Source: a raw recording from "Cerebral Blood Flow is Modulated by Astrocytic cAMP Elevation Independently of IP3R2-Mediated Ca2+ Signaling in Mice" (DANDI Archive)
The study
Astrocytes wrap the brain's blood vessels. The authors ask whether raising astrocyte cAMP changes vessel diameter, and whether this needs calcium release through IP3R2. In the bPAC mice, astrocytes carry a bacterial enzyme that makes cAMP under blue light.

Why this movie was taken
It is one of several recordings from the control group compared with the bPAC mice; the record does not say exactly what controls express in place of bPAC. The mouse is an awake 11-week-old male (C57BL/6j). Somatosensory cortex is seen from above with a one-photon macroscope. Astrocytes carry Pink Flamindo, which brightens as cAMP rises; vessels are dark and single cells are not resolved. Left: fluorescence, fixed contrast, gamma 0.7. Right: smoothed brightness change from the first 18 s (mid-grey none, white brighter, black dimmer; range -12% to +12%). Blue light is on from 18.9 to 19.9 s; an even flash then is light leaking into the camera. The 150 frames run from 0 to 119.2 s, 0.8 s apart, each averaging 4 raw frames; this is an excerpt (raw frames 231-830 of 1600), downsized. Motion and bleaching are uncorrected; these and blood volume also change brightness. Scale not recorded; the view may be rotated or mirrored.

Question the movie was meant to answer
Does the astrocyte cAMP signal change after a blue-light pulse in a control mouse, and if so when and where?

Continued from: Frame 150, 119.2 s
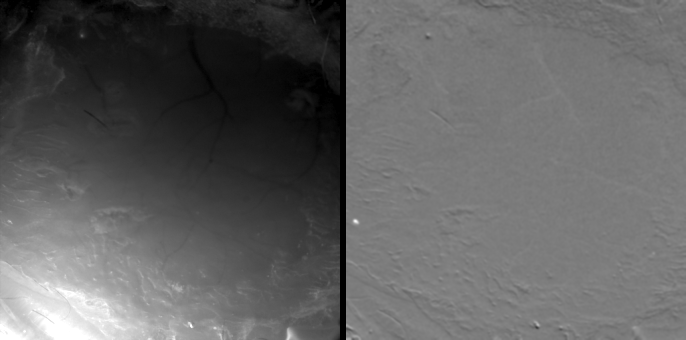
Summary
Astrocytes enclose cortical vessels with their endfeet, and adenylyl cyclases and phosphodiesterases set their cAMP. Here Pink Flamindo reports pooled astrocyte cAMP, but blood absorption and tissue movement also change its brightness. Before the pulse the parenchyma swings by about 1% either way, and surges to about 2% near the vessel trunk at 17.6 s. At 19.2 s leaked blue light adds 8 to 10% in the dim cortex; about 3% remains at 20.0 s, the pulse's tail, and the signal is at baseline by 20.8 s. Surges of about 1 to 3% then recur at irregular intervals, around 23, 28–33, 47–48, 62, 76–78 and 84–86 s, with smaller ones from 98 s on. They come with tissue displacement and the largest gain in the margin beyond the cortex. The absolute gain is nearly the same in dim and bright central cortex, so movement with added light probably explains most of it. The vessels lighten too, most at 31.2 and 76.8 s, which the much brighter flash did not cause, so reduced blood absorption probably contributes. The trunk does not measurably narrow. The parenchyma ends about half a percent below its pre-pulse level at 119.2 s.

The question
No sustained astrocyte cAMP change followed the blue pulse anywhere in the visible cortex. The movie answers this clearly for a lasting response above about 1%, but only partly for a smaller or brief one. The key views are 19.2 s (flash), 20.0 s (tail), 20.8–21.6 s (baseline), 25.6 s (baseline again after the first later surge) and 119.2 s (still near baseline). The 23.2 s rise resembles the one at 17.6 s, before any light, and does not persist. For comparison, a bPAC mouse of the same study is about 14% up in the first view after its pulse and takes most of the recording to decline; two awake controls from other mice show no rise at 20.8–24.8 s. A second awake recording of this mouse is about 1% high just after light-off, but it was surging before the pulse. Nothing here shows that the sensor could report a rise in this particular mouse, whose fluorescence is dominated by a bright edge, and one recording cannot represent the control group.

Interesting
1. Surges recur without relation to the pulse and are absent when the same mouse is anaesthetised, so I am fairly sure they belong to waking behaviour. They probably mix added light with reduced blood absorption; astrocyte cAMP beneath them is unlikely, since brief startle did not raise it significantly in other work (PMC6981284). In both awake recordings of this mouse a surge begins 2 to 3 s before the light. That may be chance or an unrecorded cue. Recording locomotion and pupil size alongside a cAMP-insensitive red protein and haemoglobin reflectance would separate these.

2. Vessels recover in a consistent order. The trunk beyond the fork and fine vessels fade first, then the trunk and side branch, and the oblique vessel peaks about 1 s later and fades last. This holds in most larger bouts here and in the mouse's other awake recording, so I am moderately confident of the order, but not of which vessels are arteries or veins. Identifying them by flow direction and measuring diameters with two-photon imaging would test it.

3. Small swings of up to about 1% at 2.4, 39.2 and 68.8 s come without detectable movement, with the trunk lightening in step. Slow vasomotion could cause them; confidence is low to moderate. A longer recording with haemoglobin reflectance would show whether they have a rhythm.

